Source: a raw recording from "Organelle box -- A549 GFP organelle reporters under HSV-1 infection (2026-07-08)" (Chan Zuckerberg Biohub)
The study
Live A549 human lung adenocarcinoma cells, each well carrying one GFP-tagged organelle marker, were left uninfected or infected with mCherry-tagged herpes simplex virus 1 (HSV-1) at MOI 3 and imaged on a spinning-disk confocal. The collection pairs organelle reporters with label-free phase, nuclear and viral signals.

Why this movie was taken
It is one field of the uninfected control (well D4) for the peroxisome marker; this marker has 18 control fields (wells A4, D4) and 32 infected fields (wells B4, C4). Top left: GFP-PEX3 (peroxisomes), maximum projection that may not span the cells' whole depth. Top right: phase reconstructed from brightfield, one plane. Bottom left: the virus's mCherry channel, one plane; no virus was added to this well. Bottom right: Hoechst (DNA), one plane. There are 7 frames, at 0, 3, 6, 9, 12, 15 and 18 h after virus was added to the infected wells; 0.351 µm per pixel. Cells can move, divide or detach unseen between frames. Fluorescence is reduced in size, with gamma 0.7 and fixed contrast; the brightest parts can saturate. Bleaching, drift and focus are uncorrected. Fields of one well may overlap and are not independent replicates. The field was not chosen for what it shows.

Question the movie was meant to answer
Without infection, what do the peroxisome signal, cells and nuclei look like over 18 h, and does anything change, as a baseline for the infected wells?

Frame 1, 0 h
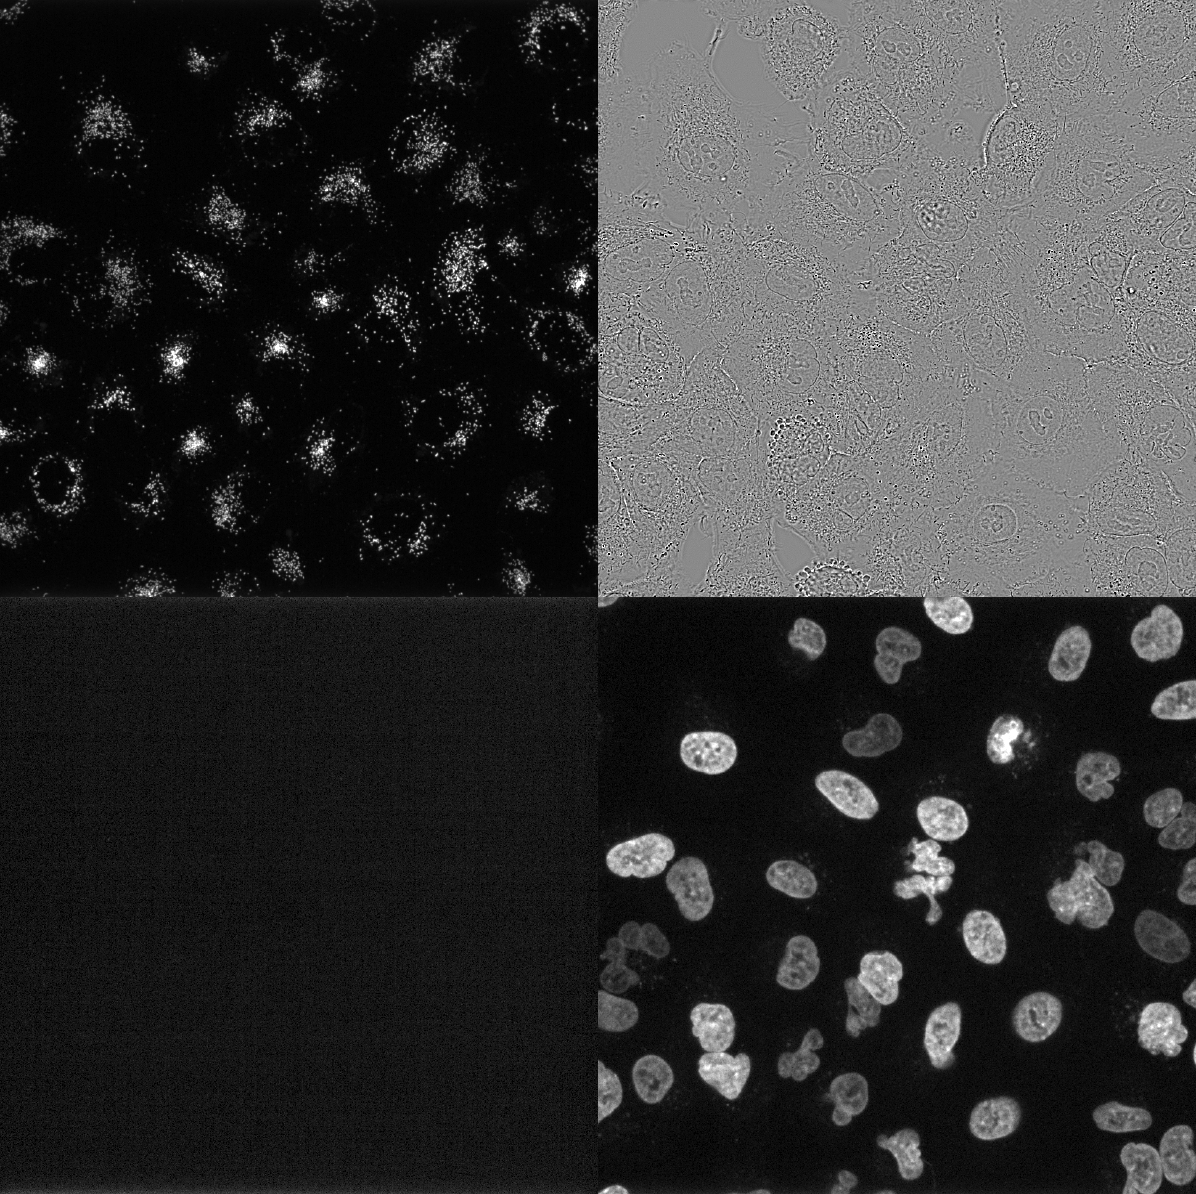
A549 cells are flat lung epithelial tumour cells, and their peroxisomes oxidise very-long-chain fatty acids, make ether lipids, handle peroxide and, through MAVS, help signal viral infection. PEX3 sits in the peroxisomal membrane, where it docks PEX19 to bring in other membrane proteins, so GFP-PEX3 reports where peroxisomes are, not how active they are. HSV-1 is reported to increase peroxisome biogenesis (PMC9366835); these uninfected cells show what happens without virus.

The cells form a spread, nearly continuous layer, and the empty mCherry channel fits the absence of virus. Most peroxisomes are separate puncta, but their arrangement differs between cells: some cells spread them in a ring around a smooth, oval nucleus, while others gather them into a dense cluster beside it. Several of the tightest clusters lie against lobed or furrowed nuclei, probably because dynein draws peroxisomes toward the microtubule-organising centre, which may also indent the nucleus.

The culture is not pristine. About a third of the nuclei are already lobed, which could reflect earlier faulty divisions, A549 aneuploidy or stress. One is bright and compact with Hoechst-stained specks beside it, but its cell is well spread, so it is not clearly dying. Two cells near the lower edge carry a fringe of round blebs on their margins, as cells do when respreading after division or when stressed. I see no clear metaphase plate. Lobed nuclei cannot by themselves indicate HSV-1.

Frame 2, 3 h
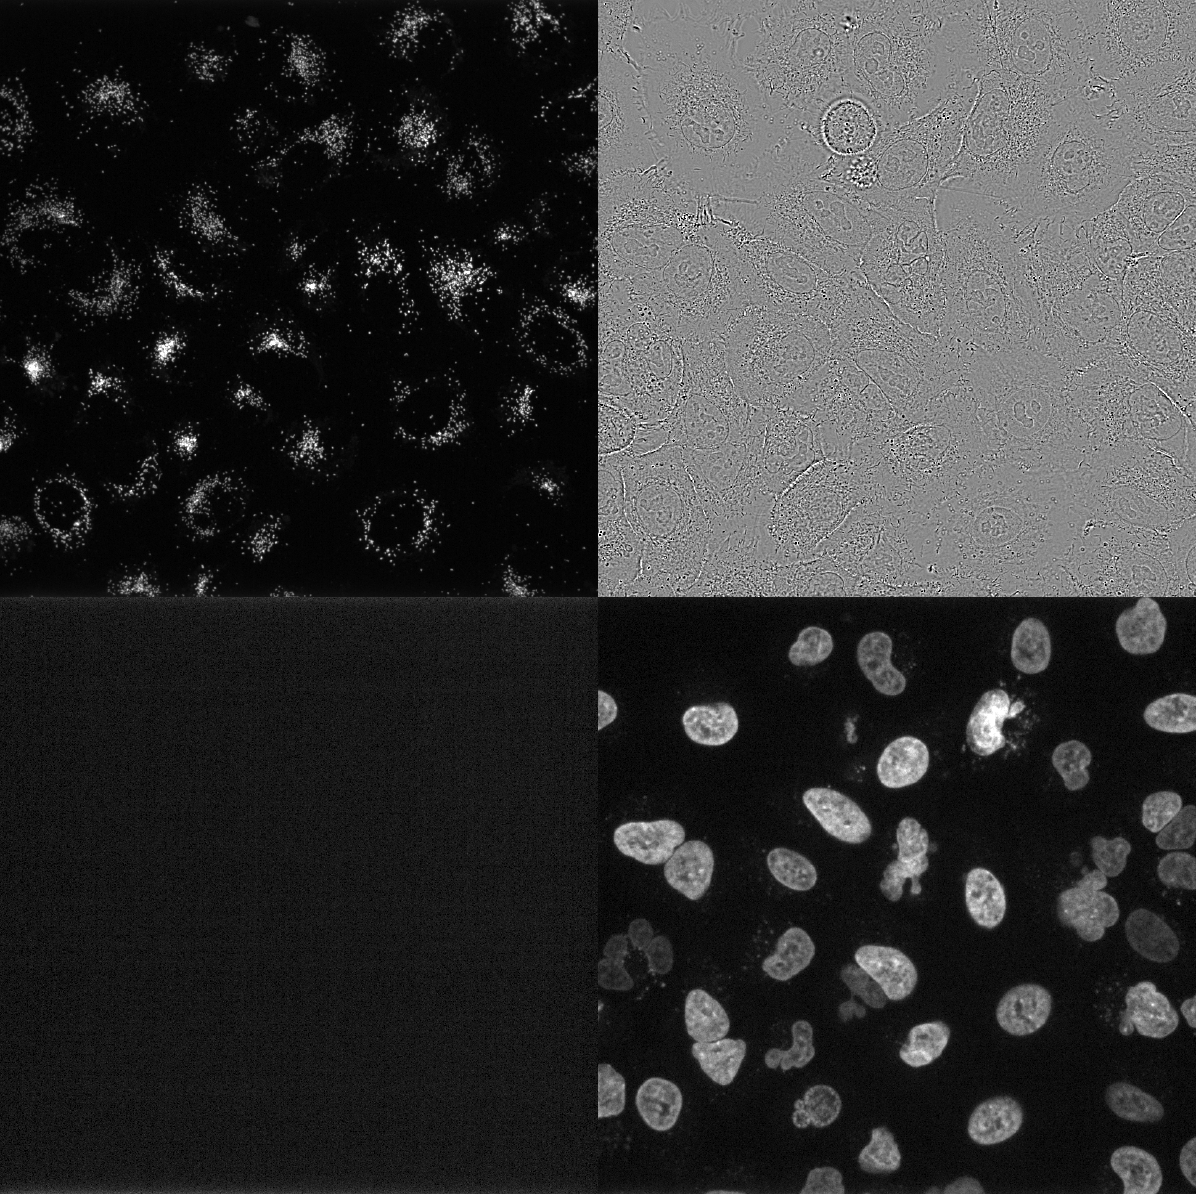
The uninfected cells are reshaping and spreading, perhaps still recovering from plating or handling. Several furrowed nuclei have become smoother and broader, including a neighbouring pair, and some gaps in the layer have narrowed. Flattening by the actin cytoskeleton could unfold the nuclear envelope, though nuclear rotation relative to the single plane could contribute. The two blebbing cells have smoothed their margins and kept lobed nuclei or gained broader ones, so the blebbing was transient and not the start of death.

The bright nucleus persists, larger and still with Hoechst-stained specks beside it, in a cell that stays spread.

One cell has rounded into a smooth, refractile sphere, with a bar of DNA about 10 by 4 µm where an oblong nucleus of about 22 by 13 µm lay. The bar is narrow but about 1.5 times as bright as that nucleus, and peroxisomes are scattered around it, so this is most likely a mitotic plate seen edge-on. The blebbed material beside it lies outside the rounded cell and may be debris; death remains possible.

Peroxisomes remain punctate, with rings and clusters largely retained; in one cell they have spread from a patch into a partial ring. The mCherry channel stays empty, so these changes need no virus.

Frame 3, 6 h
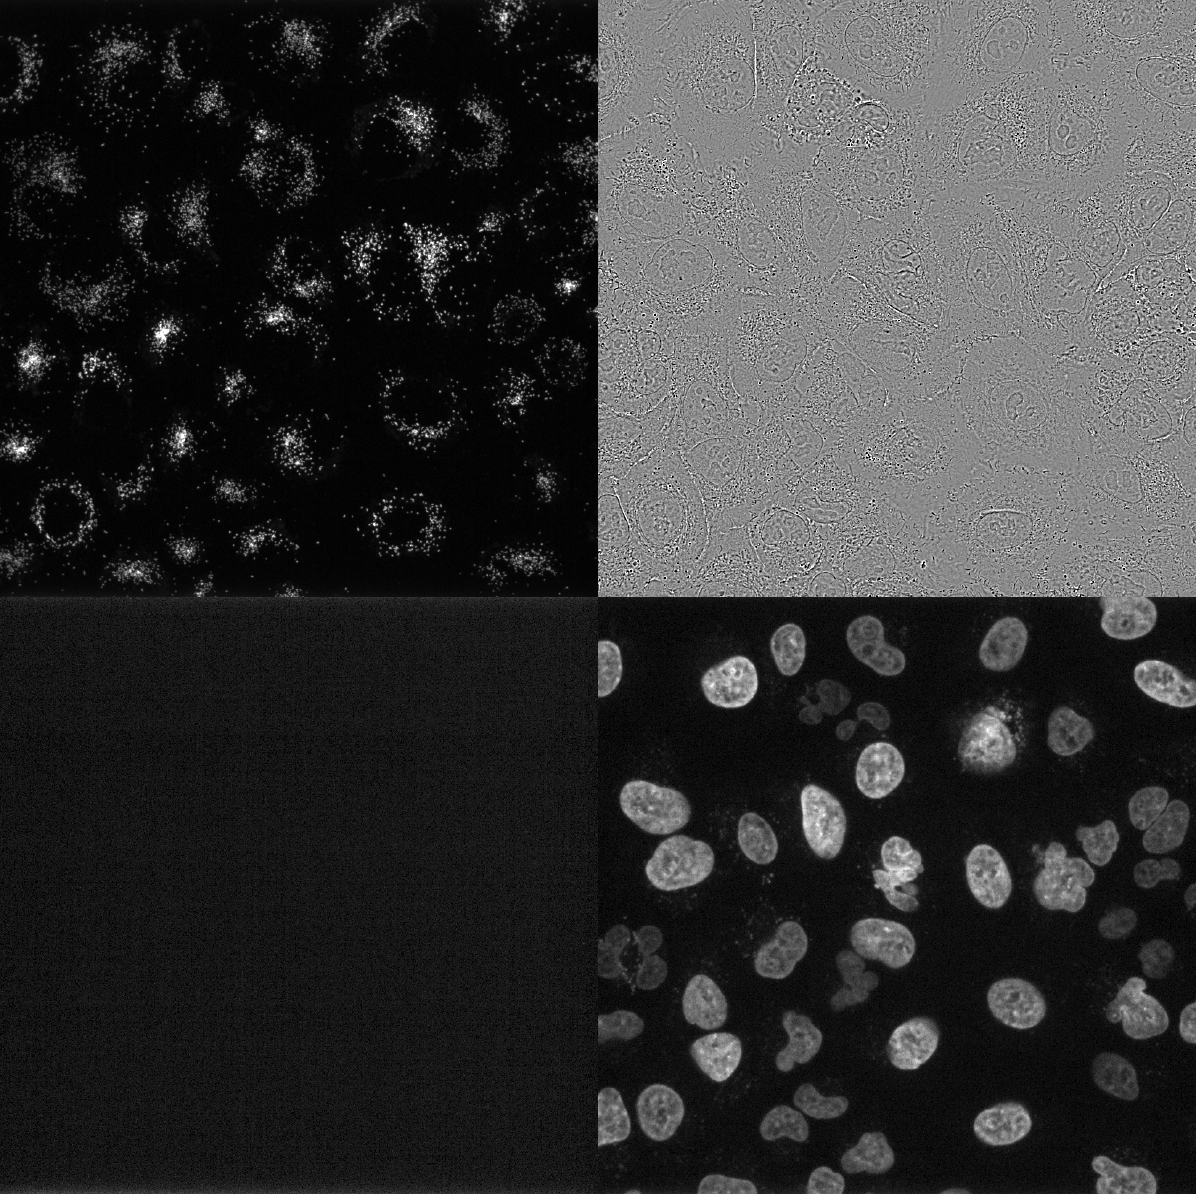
The uninfected culture is proliferating. The rounded cell with the bar of DNA is now replaced by two flattening cells with small, dim, lobed nuclei, so it has completed mitosis; blebs still fringe the new cells, as often happens while daughters respread. A second division probably occurred unseen: one dim oval nucleus has given way to two smaller ones. A third is likely where a nucleus bearing small buds became a pair of bean-shaped nuclei, and a fourth is possible at the field's edge, where an oval nucleus has become a smaller, two-lobed one.

Peroxisomes went to both sides in each of the first three. In the second case, one ring has become two smaller rings; in the first, each new cell has its own group of puncta, and in the third the groups sit on the far sides of the paired nuclei. Sharing existing peroxisomes means neither daughter has to make its whole set anew.

The lobed daughter nuclei support division as one source of the culture's irregular nuclei, through chromosome missegregation or incomplete rounding after the envelope reforms.

The bright nucleus with Hoechst-stained specks survives, rounder and about a third dimmer, so less condensed, though slight defocus could contribute. Elsewhere, peroxisomes remain punctate and the mCherry channel stays empty.

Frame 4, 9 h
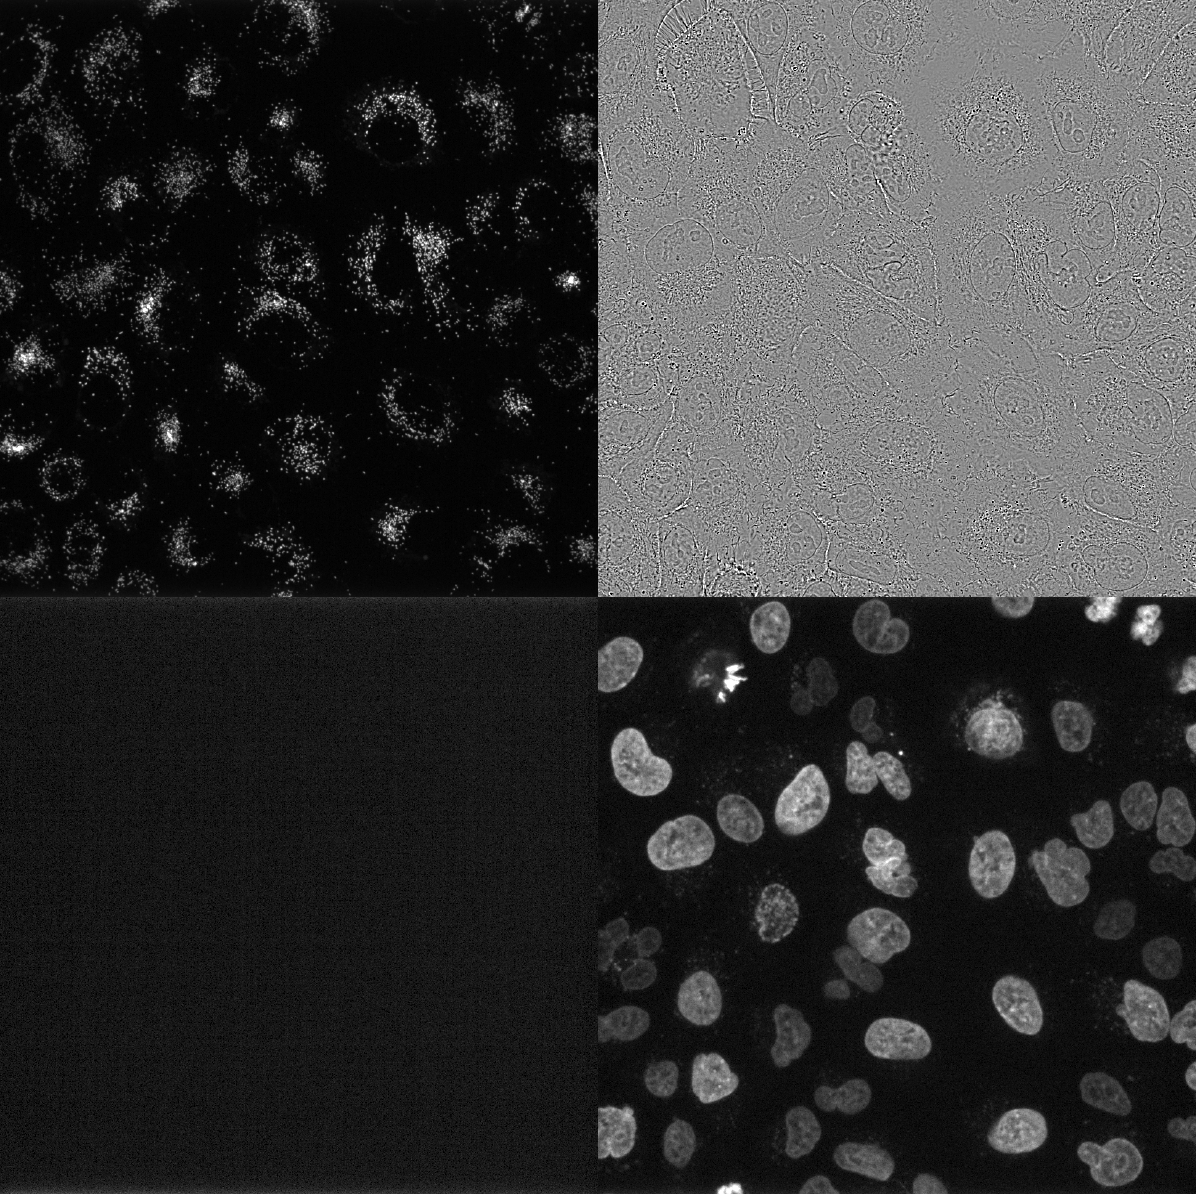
The uninfected cells keep dividing, and several stages of mitosis are now visible. One large cell has rounded up within a fan of retraction fibres, which anchor mitotic cells to the substrate. Its formerly smooth nucleus is now a cluster of bright, condensed DNA fragments, probably chromosomes in prometaphase, though one plane cannot show their full arrangement. Its peroxisomes lie as separate puncta beside them. Another nucleus has turned granular with a ragged edge, suggesting prophase.

At the upper edge, one nucleus has given way to two bright, compact DNA masses about 17 µm apart, probably late anaphase or telophase. Many of this cell's peroxisomes form two tight clumps between the masses. In dividing HeLa cells they were instead reported at the spindle poles (PMC2633614), so the route of sharing may differ here. A condensed mass in a rounded, blebbing cell at the lower edge is probably mitotic too.

Two divisions probably finished unseen: a bright oval nucleus is now a closely spaced pair flanked by two peroxisome groups, and a ringed cell near the lower edge has become two smaller ringed cells.

Peroxisome layout also shifts in both directions in cells with intact nuclei. The speckled cell has spread its cluster into an arc, while another cell has gathered its ring to one side, perhaps through changing microtubule transport. Neither layout alone can mark infection. The mCherry channel stays empty.

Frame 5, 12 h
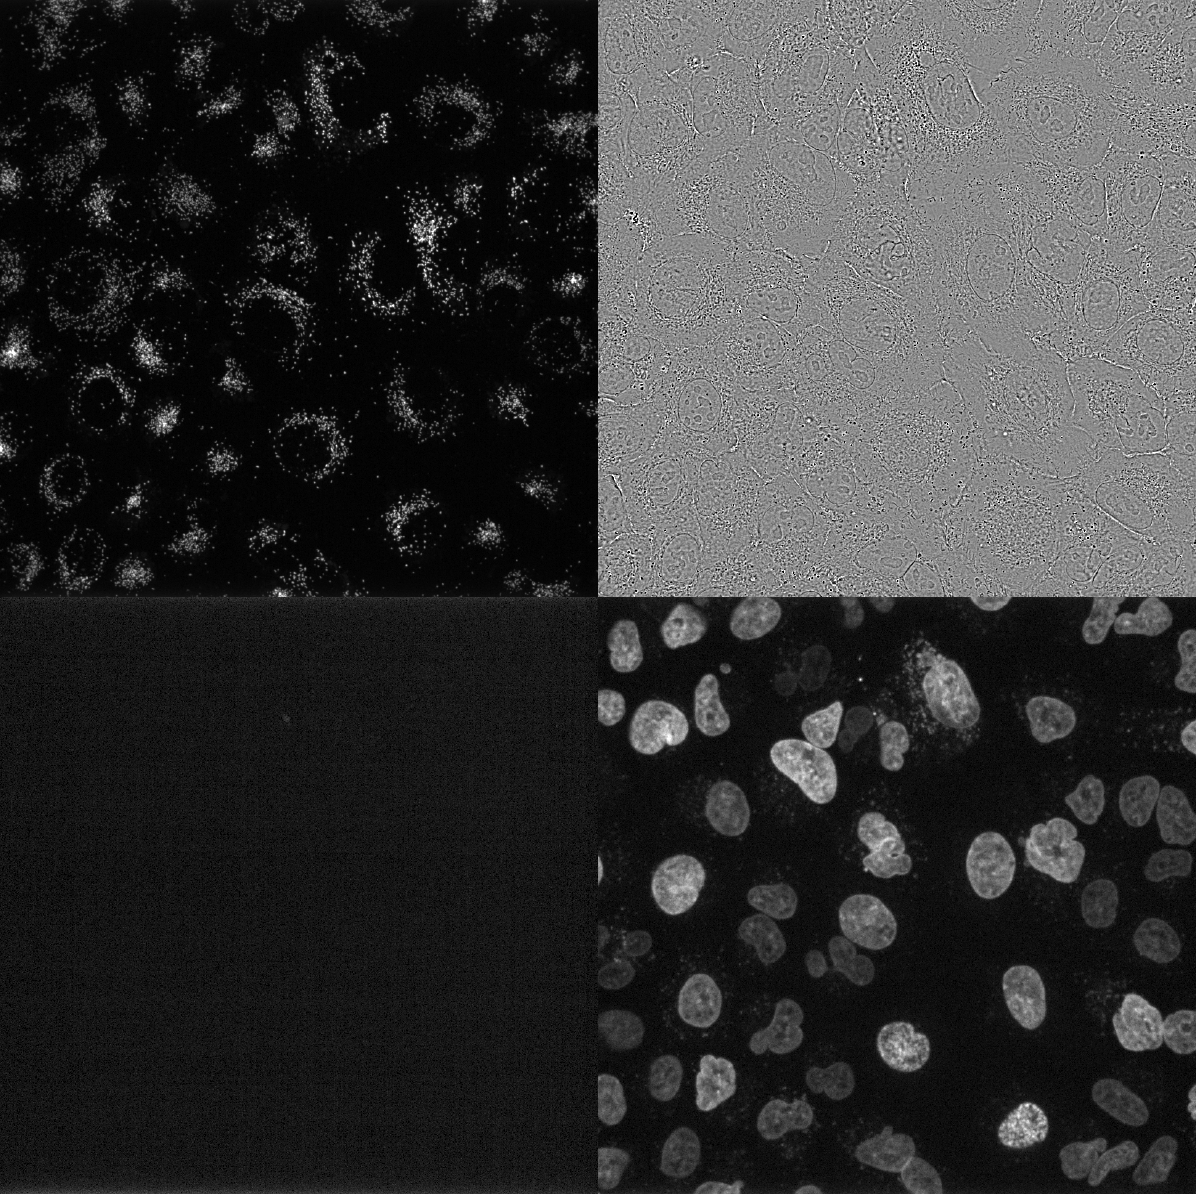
The uninfected cells keep cycling, and the nucleus I suspected of prophase has been replaced by two dim, closely spaced nuclei, each with its own peroxisome group. The prometaphase cell has also probably divided: two new nuclei lie where it was, near a small DNA body that may be a micronucleus from a lagging chromosome, though I cannot trace this lineage with certainty. The two compact DNA masses at the upper edge have decondensed into a pair of elongated, lobed nuclei, which confirms that division; their peroxisomes no longer sit in tight clumps between them but in looser groups beside each nucleus.

Two more nuclei have become rounder and coarsely granular, as when chromatin condenses in late G2 or prophase. Peroxisomes encircle one of them. In the other, which had gathered them to one side, they have opened into a broader arc over about half the nucleus without encircling it. Perhaps microtubules reorganise before mitosis and loosen such clusters.

The cell with cytoplasmic Hoechst specks remains viable-looking. It has moved, its nucleus has lengthened, and its specks are more numerous and more widely scattered, with peroxisomes in an open arc on the same side. Elsewhere peroxisomes stay punctate. A single faint mCherry speck, probably autofluorescent debris, does not look like viral expression in a cell.

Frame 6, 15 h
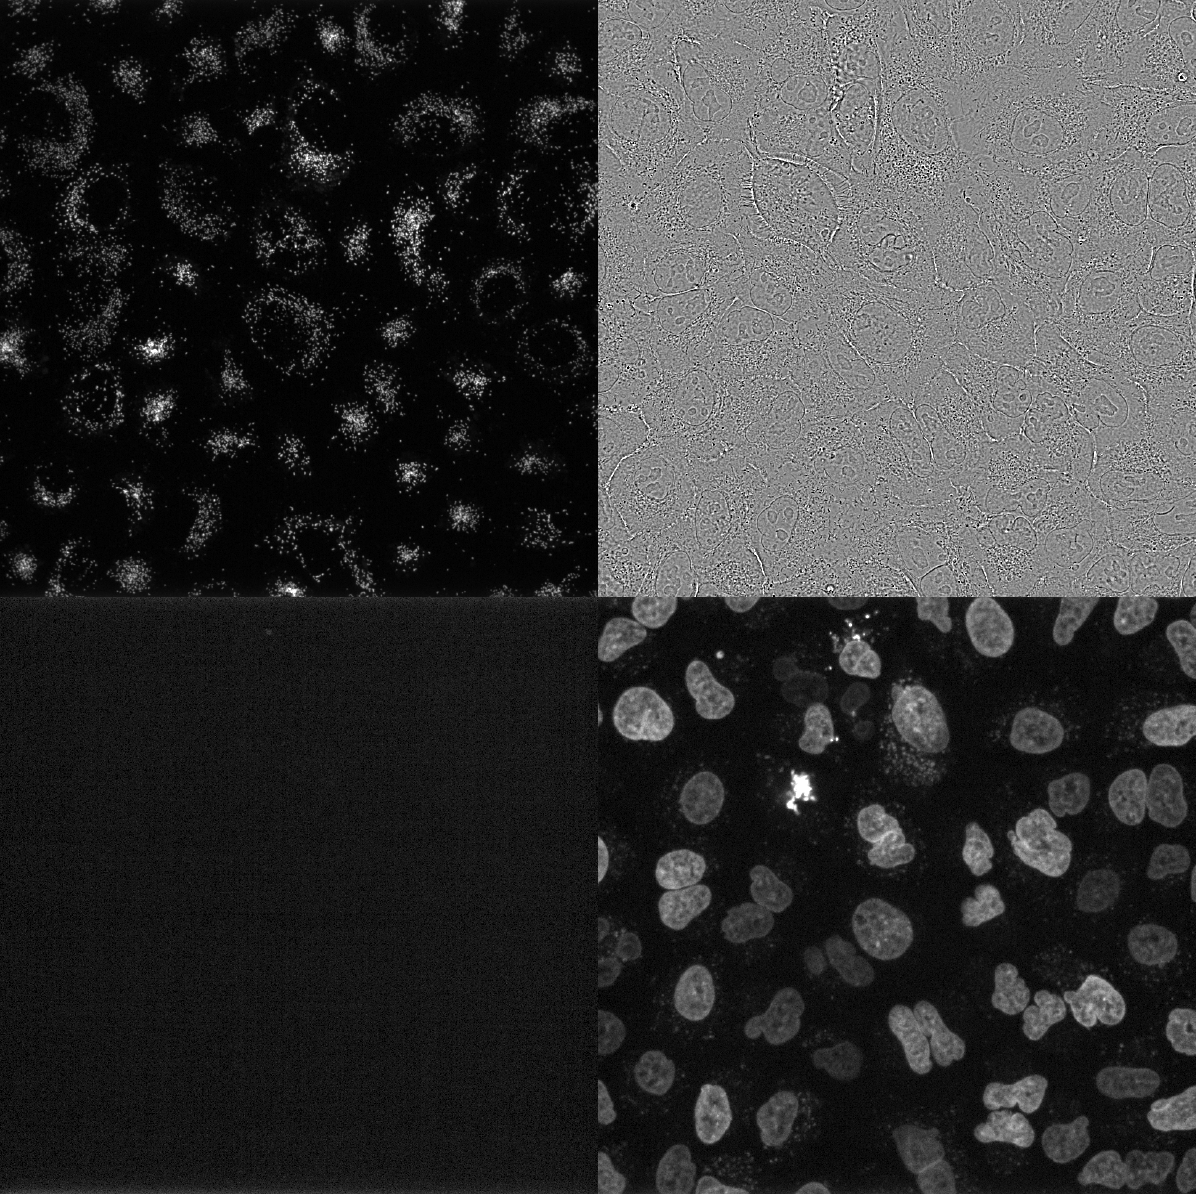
The uninfected cells go through a burst of division: at least five nuclei seem to have become pairs since 12 h, including both granular ones, which supports my late G2 or prophase reading. Many of the new daughter nuclei are lobed. Another cell, rounded within a fan of retraction fibres, holds one compact, ragged mass of condensed chromosomes, so it is in prometaphase or metaphase, with its peroxisomes dispersed.

Division also resets peroxisome layout. Several mothers had rings or arcs, whereas their daughters mostly hold compact groups, often on the far sides of the paired nuclei; one pair still has them scattered. The groups probably reflect early-G1 microtubules gathering peroxisomes near centrosomes inherited from the spindle poles, where HeLa cells carry them through division (PMC2633614). A tight cluster beside a lobed nucleus does not date the cell, though, because one dim, many-lobed nucleus at the field's edge has held such a cluster since 0 h.

In the speckled cell, Hoechst specks and peroxisomes have slid together by roughly 30° around the nucleus, from its flank toward one end, suggesting that the surrounding cytoplasm reorganised as a unit or the cell turned. A faint mCherry speck lies beside bright Hoechst-stained debris, about 30 µm from the one at 12 h, again fitting autofluorescence.

